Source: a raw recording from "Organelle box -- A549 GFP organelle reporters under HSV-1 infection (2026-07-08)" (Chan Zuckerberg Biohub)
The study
Live human A549 lung adenocarcinoma cells, each well carrying one GFP-tagged organelle marker, are filmed uninfected or infected with mCherry-tagged herpes simplex virus 1 (HSV-1) at MOI 3. The collection pairs organelle, label-free, nuclear and virus signals in the same fields.

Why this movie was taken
It is one uninfected control field of the PEX3 set (18 control fields, wells A4 and D4; 32 infected fields, wells B4 and C4). It was not chosen for what it shows. Top left: GFP-PEX3, a peroxisome marker, as a maximum projection that may not span the cells' whole depth. Top right: label-free phase, one plane. Bottom left: the viral mCherry channel, which reports infected cells, one plane; no virus was added here. Bottom right: Hoechst (DNA), one plane. Spinning-disk confocal, 0.351 µm per pixel. Seven frames, at 0, 3, 6, 9, 12, 15 and 18 h after virus was added to the infected wells; cells can move, divide or detach unseen between frames. Fluorescence is shown at fixed contrast with gamma 0.7, so the brightest parts can saturate. Bleaching, drift and focus are not corrected.

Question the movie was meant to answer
Without virus, what do the peroxisome signal, nuclei, cell number and cell shape do over 18 h, as a baseline for the infected wells?

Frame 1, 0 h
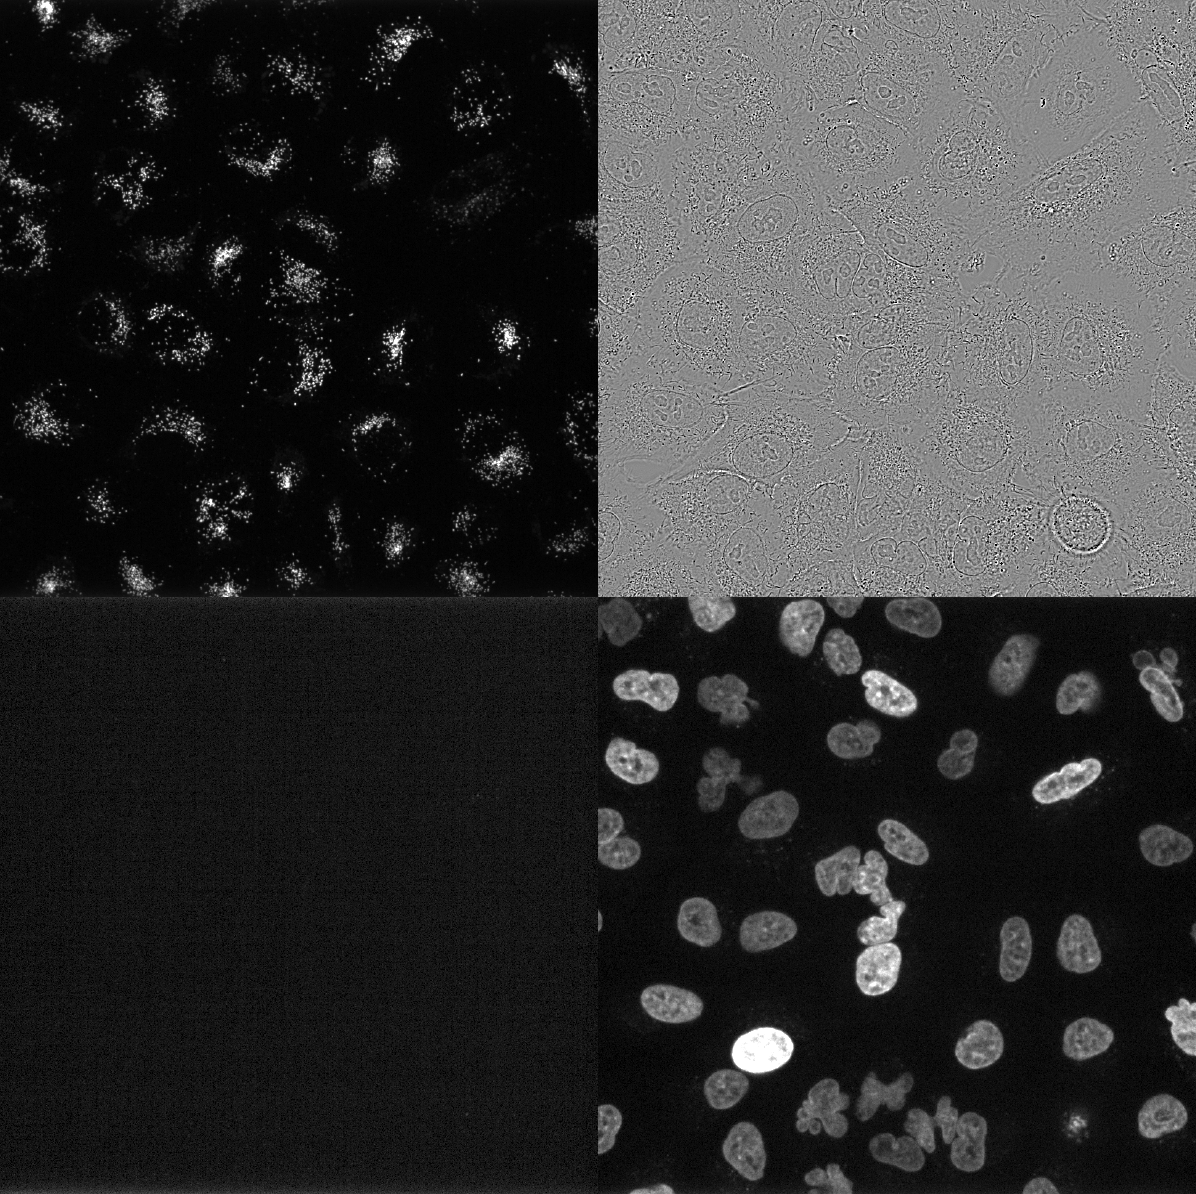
These A549 cells form a spread, nearly continuous epithelial sheet, and GFP-PEX3 marks their peroxisomes. PEX3 sits in the peroxisomal membrane and receives PEX19 carrying newly made membrane proteins, so it is needed to build the organelle. Peroxisomes oxidise very-long-chain fatty acids, make ether lipids, break down peroxide and host some antiviral MAVS signalling. In other work, HSV-1 infection increased peroxisome number (PMC9366835), so this uninfected field shows how much change growth, division and imaging cause alone.

At 0 h most cells are flat and attached, with nucleoli visible in phase. Their peroxisomes are separate puncta, gathered beside the nucleus or curved around it, as expected if microtubule transport holds them near the cell centre. PEX3 brightness varies between cells, and one elongated cell has only dim puncta over a faint haze, probably from uneven reporter expression. The viral channel is empty.

Many nuclei are smooth ovals, but a sizeable minority are deeply lobed or have small satellite bodies. Earlier faulty divisions could explain this, so abnormal nuclear shape alone cannot be read as infection. One cell has rounded up, with faint, granular Hoechst signal; it may be in mitosis with its chromosomes outside this plane, or dying.

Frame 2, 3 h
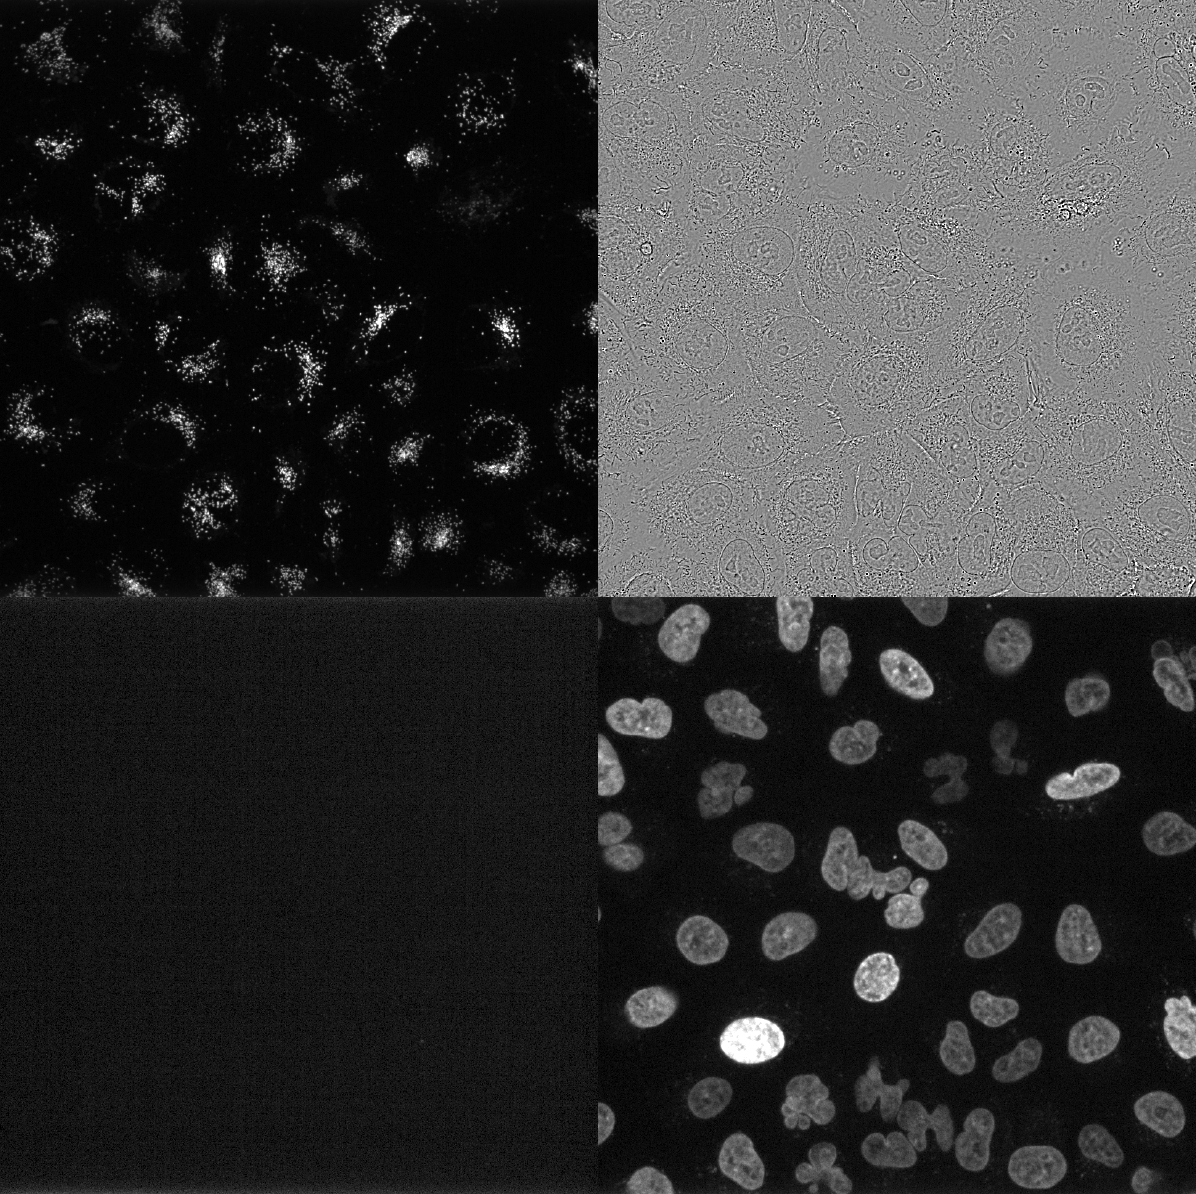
The sheet stays healthy and proliferative. At least one division probably occurred in this interval, although no mitosis was caught. Three small, smooth nuclei lie where there was a single larger one, each near its own peroxisome cluster. Two of them together carry about as much Hoechst as the single nucleus did, so they are probably its daughters; the third is dimmer and probably moved in. Elsewhere, a two-lobed nucleus has been replaced by two dim, lobed nuclei with separate clusters. That could be another division, with imperfect chromosome segregation leaving misshapen daughters.

The rounded cell is gone. Flat cells occupy its place, with a small intact nucleus close by that resembles the dim third nucleus in size and Hoechst content, so these two may be its daughters. That favours mitotic exit over death, but unseen detachment remains possible.

Peroxisomes remain discrete puncta with no obvious rise in number or brightness per cell. Some clusters have opened into crescents around the nucleus, probably through microtubule-based transport and cell movement. The dim, elongated cell now has coarse vesicles beside its nucleus, perhaps endolysosomes or vacuoles. The viral channel stays empty, so all this is baseline turnover.

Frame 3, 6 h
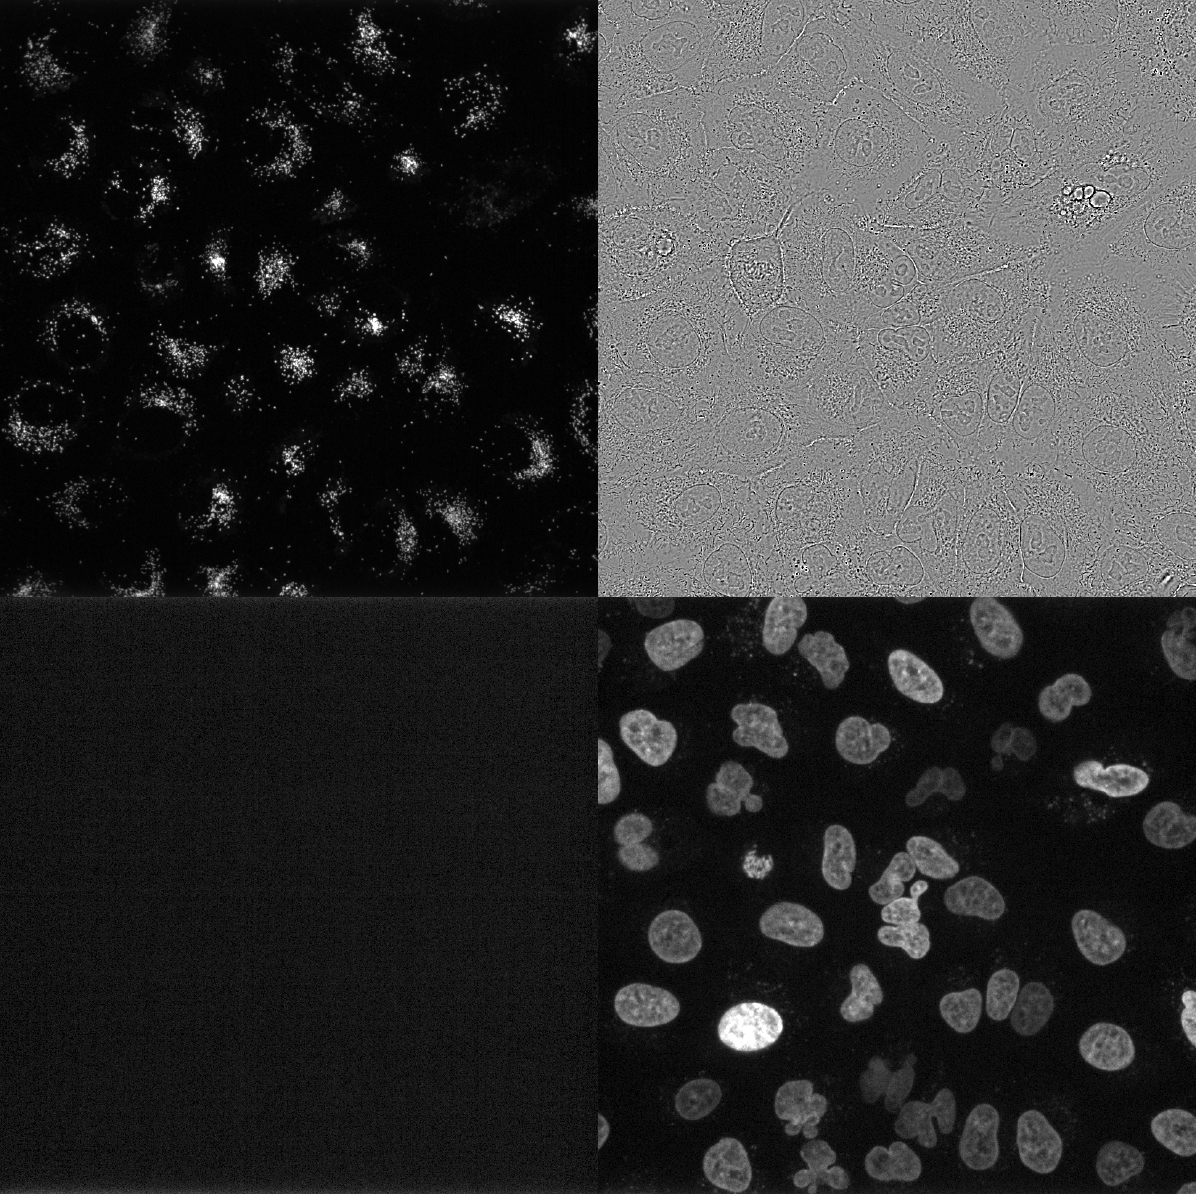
Division continues in the uninfected sheet, and one cell now appears caught in mitosis. It has drawn in its edges, leaving thin attachments to its neighbours, and its large oval nucleus has become a small, coarse clump of condensed chromatin. This is probably prometaphase; early apoptosis could look similar, but there is no blebbing. Its few, dim peroxisomes lie loosely around the chromatin.

A compact nucleus with bright, coarse chromatin at 3 h has been replaced by two dimmer, indented nuclei, each beside its own peroxisome cluster. It was probably in late G2, and the daughters inherited the peroxisomes. The earlier probable daughters remain separate, and the two dim, lobed nuclei stay misshapen.

The PEX3-dim cell's vesicles have swollen into large vacuoles. Hoechst-positive specks overlap them, perhaps dye trapped in acidic endolysosomes, suggesting stress without infection. Elsewhere, peroxisomes shift between crescents and compact clusters without an obvious rise in number. The viral channel stays empty.

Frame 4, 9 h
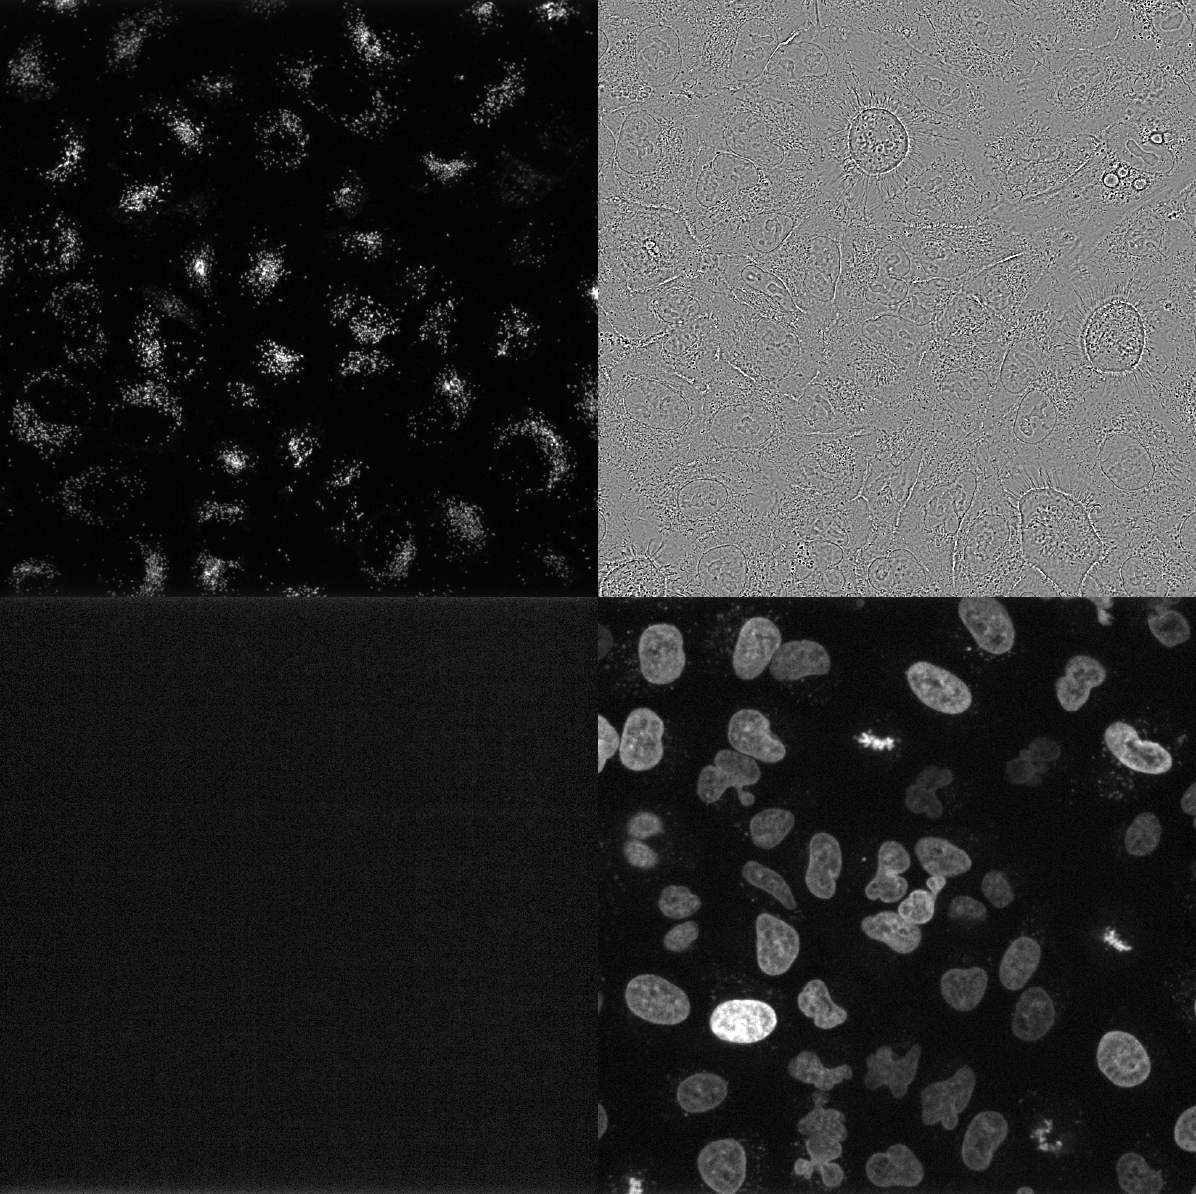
The uninfected sheet is now dividing actively. Two cells have rounded up, held by radiating retraction fibres, and their chromosomes form narrow bars: metaphase plates seen edge-on. One had a two-lobed nucleus at 6 h, so an abnormal nuclear shape does not prevent entry into mitosis. A third, larger cell is retracting around scattered chromatin clumps, probably in prometaphase. A fourth, cut by the field edge, is rounded with retraction fibres and a bright chromatin clump, so it too is probably mitotic.

The condensed cell from 6 h has given way to two flat, intact nuclei, which favours completed mitosis over apoptosis. Both have only dim PEX3 nearby, like the probable mother. At least two other single nuclei have been replaced by close pairs of small nuclei, probably further divisions.

In one metaphase cell the peroxisomes have opened from a crescent into a ring of separate puncta, and in the other a tight cluster has loosened. Rebuilding interphase microtubules into a spindle probably releases them from the cell centre, helping both daughters inherit some. In HeLa and HEK293 cells, metaphase peroxisomes gather at the two spindle poles (PMC2633614); no such pair of clusters is evident here. The stressed cell survives with fewer large vacuoles. The viral channel stays empty.

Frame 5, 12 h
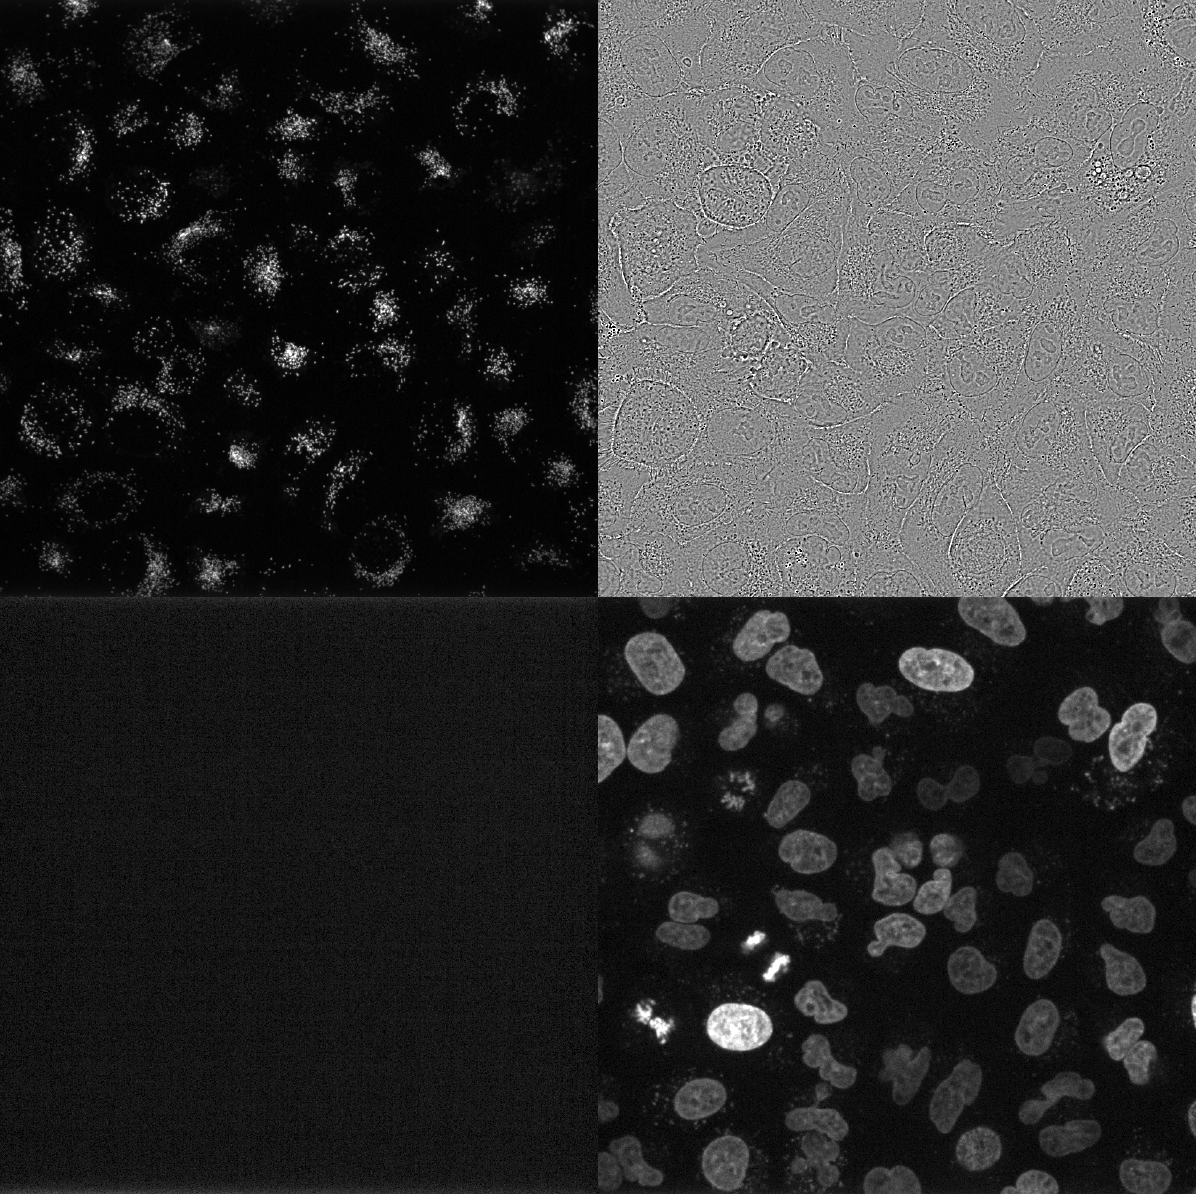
The uninfected sheet is completing one set of divisions while other cells enter mitosis. In place of the two metaphase cells and the large prometaphase cell lie pairs of flat nuclei, so those divisions probably finished. The first pair is dim and lobed, suggesting that abnormal nuclear shape can arise at mitotic exit. A large cell with a broad peroxisome crescent has also been replaced by paired nuclei and two clusters.

Peroxisomes from both metaphase cells now form two compact clusters, one near each daughter, supporting release during mitosis and regathering, probably as interphase microtubules return. The existing pool is shared out, with no clear rise per cell.

Another cell is in anaphase or telophase, its chromosomes in two parallel bars. Two rounded cells hold irregular chromosome clumps, probably in prometaphase, and their peroxisomes have spread out; one had a lobed nucleus at 9 h.

The stressed cell now holds many small vesicles and more Hoechst-positive specks. Similar specks surround a binucleate cell that has drawn in its edges, its nuclei blurring as they leave the plane, and fainter ones appear in other cells, so they are not peculiar to the vacuolated cell. The viral channel stays empty.

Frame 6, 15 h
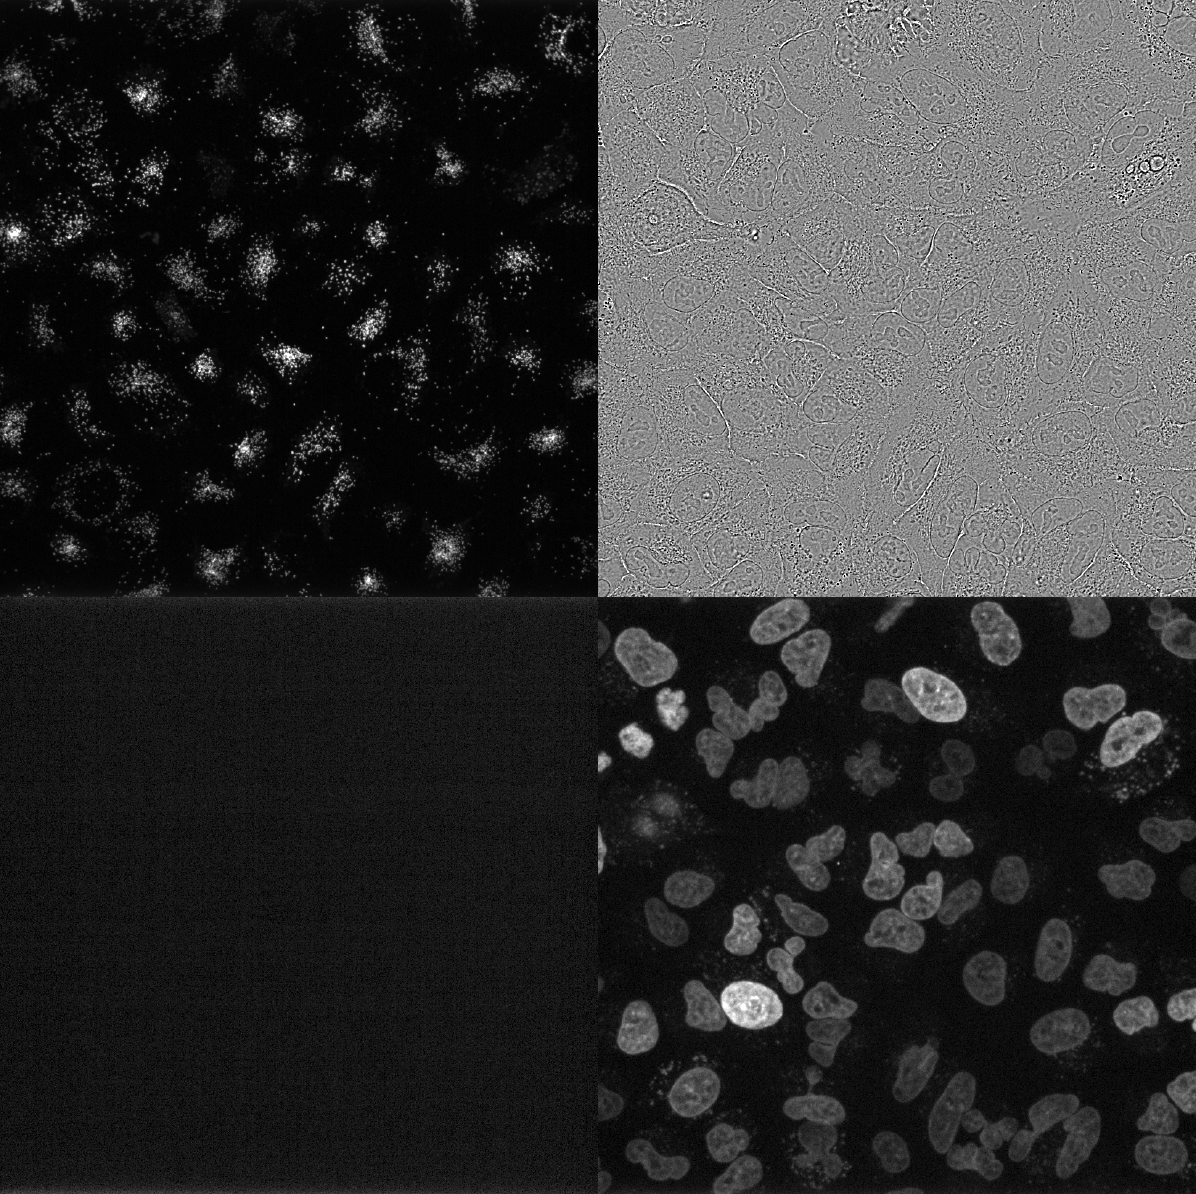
The divisions caught at 12 h have mostly finished, and the sheet is more crowded with small, flat, paired nuclei. The two anaphase bars, which showed no obvious lagging chromosomes, are now two lobed nuclei, the clearest evidence so far that abnormal nuclear shape can arise at mitotic exit, perhaps as the nuclear envelope re-forms. Both prometaphase cells have probably divided too. A round, granular nucleus at 12 h, probably in prophase, has given way to several small, lobed bodies, suggesting missegregation.

A large nucleus has become two compact, ragged, bright ones, probably in telophase or early G1. A third, similarly ragged body is cut by the field edge beside them, where a neighbouring large nucleus lay, so a second division or a three-way split is possible. Peroxisomes around this pair are still scattered, whereas most other cells hold compact clusters, consistent with regathering after division. Sharing now leaves many small clusters, with no clear rise per cell.

One newly visible cell is contracted and knobbly, with a dim, rod-like nucleus and a faint PEX3 haze. It may be dying, since mitotic chromosomes should be brighter. The stressed cell keeps an intact nucleus, and the viral channel stays empty.

